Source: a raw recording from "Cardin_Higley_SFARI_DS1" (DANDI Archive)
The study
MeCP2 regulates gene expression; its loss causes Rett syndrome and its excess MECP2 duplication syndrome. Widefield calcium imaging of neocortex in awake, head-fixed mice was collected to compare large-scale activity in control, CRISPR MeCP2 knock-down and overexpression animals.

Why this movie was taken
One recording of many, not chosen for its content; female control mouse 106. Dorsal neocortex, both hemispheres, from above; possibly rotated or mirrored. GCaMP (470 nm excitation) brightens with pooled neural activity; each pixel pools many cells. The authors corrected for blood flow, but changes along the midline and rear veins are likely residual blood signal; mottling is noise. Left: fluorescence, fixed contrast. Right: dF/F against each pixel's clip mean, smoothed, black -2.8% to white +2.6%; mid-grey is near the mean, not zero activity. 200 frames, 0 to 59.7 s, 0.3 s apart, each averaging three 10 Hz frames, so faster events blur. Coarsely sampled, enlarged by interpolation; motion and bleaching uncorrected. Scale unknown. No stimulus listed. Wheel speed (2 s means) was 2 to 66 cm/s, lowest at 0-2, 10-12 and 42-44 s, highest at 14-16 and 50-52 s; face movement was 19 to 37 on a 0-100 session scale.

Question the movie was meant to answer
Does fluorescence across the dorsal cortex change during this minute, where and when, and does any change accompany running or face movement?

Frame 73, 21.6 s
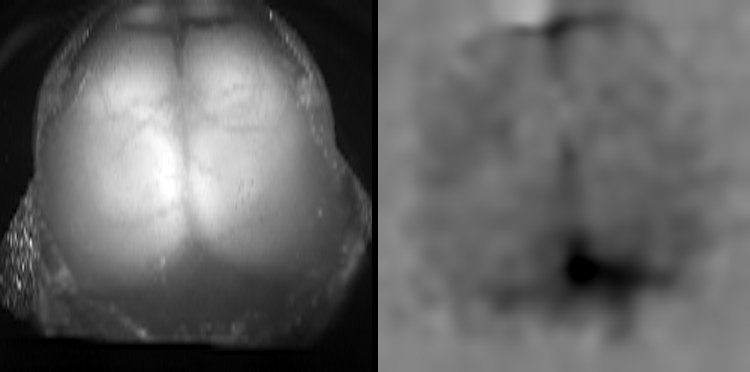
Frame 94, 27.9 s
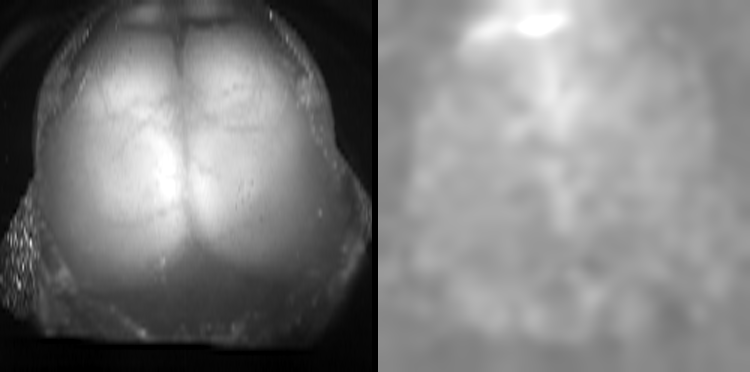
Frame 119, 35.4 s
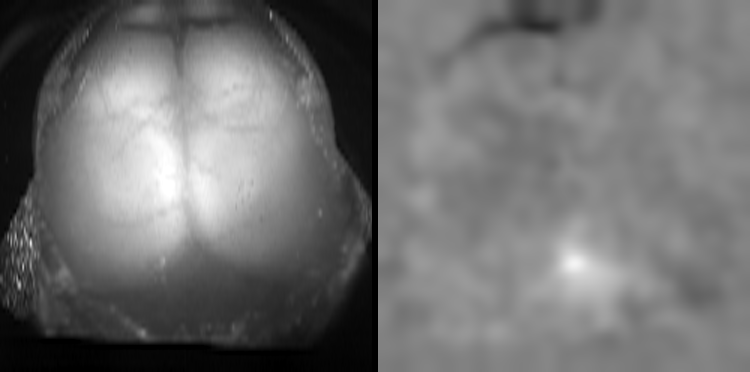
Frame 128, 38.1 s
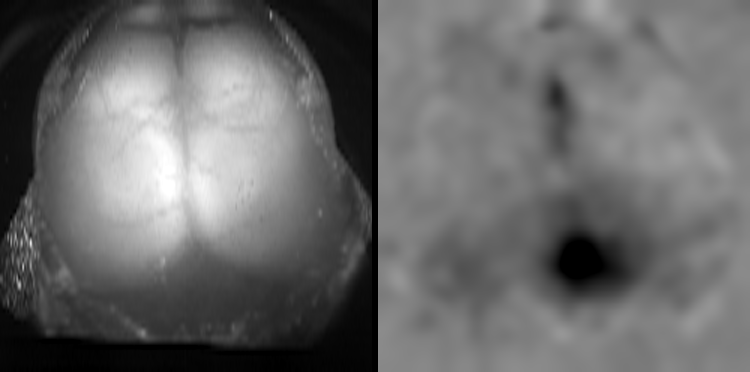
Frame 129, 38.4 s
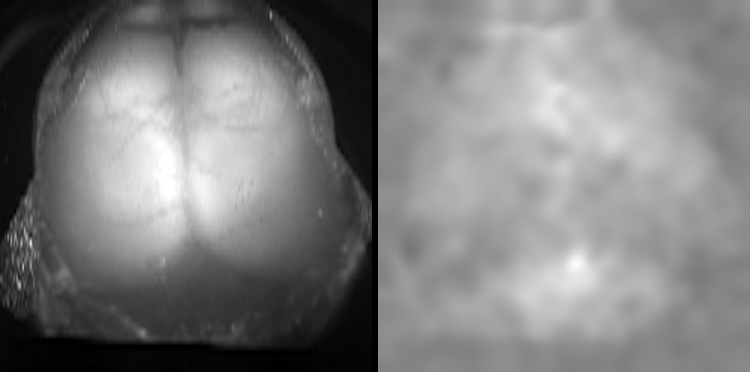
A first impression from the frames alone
Paired central cortex stays relatively bright while the midline veins are deeply dark. Seen at 30.9 s (note 10): both patches stay above their surroundings while the confluence and sagittal sinus are dark. Blood spreading from the midline should dim them. The earlier analysis found that, after vein, border and lateral signals were allowed for, the patches varied with face movement (about 0.5) more than with running (about 0.2). Inference: this is the best candidate for local neuronal activity separable from blood. The region was chosen after it was seen, so the correlation may be inflated.

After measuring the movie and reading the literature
Bright cortex patches beside dark veins: likely movement
In one awake mouse two patches of cortex stayed slightly bright for one frame while the large veins went dark, and brightness in those places relative to nearby cortex followed face movement in several other recordings, but the link depends on what is subtracted and blood flow could not be excluded.

The tests that would decide between neurons and blood, a reference channel or a GFP mouse, cannot be run here, and one that could be run came out against the claim: with the brain-wide mean removed, the patches follow face movement beyond chance in 0 of 5 held-out movies.

What is seen is sound. At 30.9 s the veins are dark (confluence -2.5%, sagittal sinus -1.8%) while the central patches sit at +0.6% and +0.2%. Both panels agree and the image did not measurably shift sideways. With veins and lateral cortex removed it is the highest of 200 frames, but without the sagittal-sinus term it is 47th. It is the tail of a broader brightening. In 18 of the 20 darkest-confluence frames the patches are dim, and the pattern recurs only in the same mouse. The three-frame averaging could also have merged a brightening and a darkening in quick succession. Frame 104 does not by itself separate neurons from blood.

The face link is the better half. I fixed the patches and tested five other movies. With veins, lateral cortex and running removed, 4 of 5 exceed 0.3 (0.71 in the same mouse, 0.73, 0.38, 0.36; 0.04 in 20030), mean 0.44 against a null SD of 0.09. Patch minus lateral cortex is positive in 5 of 5. Mice 03 and 02 hardly ran, and anterior cortex does not share the link. In the main clip it survives removal of the bin containing frame 104.

Several results narrow it. Both patches separately exceed 0.3 in only 2 of 5; the left is near zero in three. The veins follow face as strongly as the patches do. Other reference choices abolish the link in single movies. In 03 and 02 the face-linked field is wide, and other positions do better than the patches. So central cortex follows face movement more than lateral cortex does; a focal pair is shown only in mouse 106 and, loosely, mouse 03.

Movement-related activity in somatomotor cortex remains the likeliest cause (about 50%), by inference. Blood is close behind: GFP itself changes with locomotion (PMC12119086). The face score cannot name a body part, since face and forelimb movements are tightly linked, and no atlas was aligned.

The record reports no analysis, and I found no paper on the dataset. The nearest, PMC10731520, maps whisker and forelimb movement with limb video and blood controls. What is left as new is small. A 405 nm or GFP control with frame-by-frame limb and whisker video would settle it.

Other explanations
1. Regionally uneven or imperfectly corrected blood signal (about 30%). For: GFP signals change with locomotion in widefield (PMC12119086); the confluence and sinus follow face too; patch and confluence correlate 0.34-0.81 at zero lag. Against: residual decorrelates within about 1 s and has no vessel shape in the maps. The deciding tests (reference channel, GFP mouse) cannot be run here.
2. A cortex-wide arousal or body-movement signal that looks local because of which regions are subtracted (about 17%). For: link vanishes with brain-wide mean removed in all five held-out movies; broad field in 03 and 02. Against: in the main clip the link survives that subtraction (0.31, p 0.03) and the maps show two spots.
3. Chance or region chosen after viewing (about 2% for the face link). Against: held-out mean above. For the single frame it is a real concern: rank depends on the sinus term, and the best-of-153 position in the main clip was chosen there.
4. In-plane motion, display, smoothing (<1%). Axial motion not measurable.

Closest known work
Nearest: PMC10731520 (Meso-Py), passages opened. Same: widefield GCaMP in head-fixed mice, movement separated by regression; forelimb movement linked to somatosensory areas; Fig. 4 caption 'confirms somatotopic representation of whisker and forelimb behaviors' (figure not seen). Differs: social contact, whisker/limb video, reflectance correction and GFP mice. Left as new: only that fixed central patches in these clips follow a coarse face score.
PMC11136495, passages opened: whisker motion energy and walking speed correlate with activity in most cortical areas (two-photon, example session).
PMC12119086, opened: GFP responds to locomotion in widefield V1 and ACC; nearest case for the blood rival; not face.
PMC10120783, passages opened: 405 nm correction may leave vessel artefacts during locomotion.
PMC6510533, passages opened: ongoing activity bilateral, strongly in S1.
PMC13345138, passages opened: face and forelimb movements tightly linked.
PMC9991922, passages opened: encoding model with facial movements.

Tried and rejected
Motion, panels, duplicates: no artefact. Frame 104 as a repeating event: fails outside mouse 106. Vein lag: inconsistent over movies, undecided. Twelve choices of signal and reference: held-out means run from -0.03 (global mean) to 0.50 (patch minus lateral). Patch minus anterior and lateral surround gave no link in the same mouse (0.25, ns). Position test: patch ranked 1st of 153 in the main clip, then 7th, 5th, 46th, 62nd and 80th in same mouse, 105, 03, 02, 20030. Alignment to other mice is by eye; 20030 is rotated and least certain. 
Could processing have produced it? Three-frame averaging can mix a fast brightening into a dark-vein frame and so blur their order; the clip-mean baseline makes 'bright' relative only; 5-pixel smoothing should spread vein darkness, not brightness; one minute gives 30 face bins. None explains held-out correlations, but the first could contribute to frame 104.

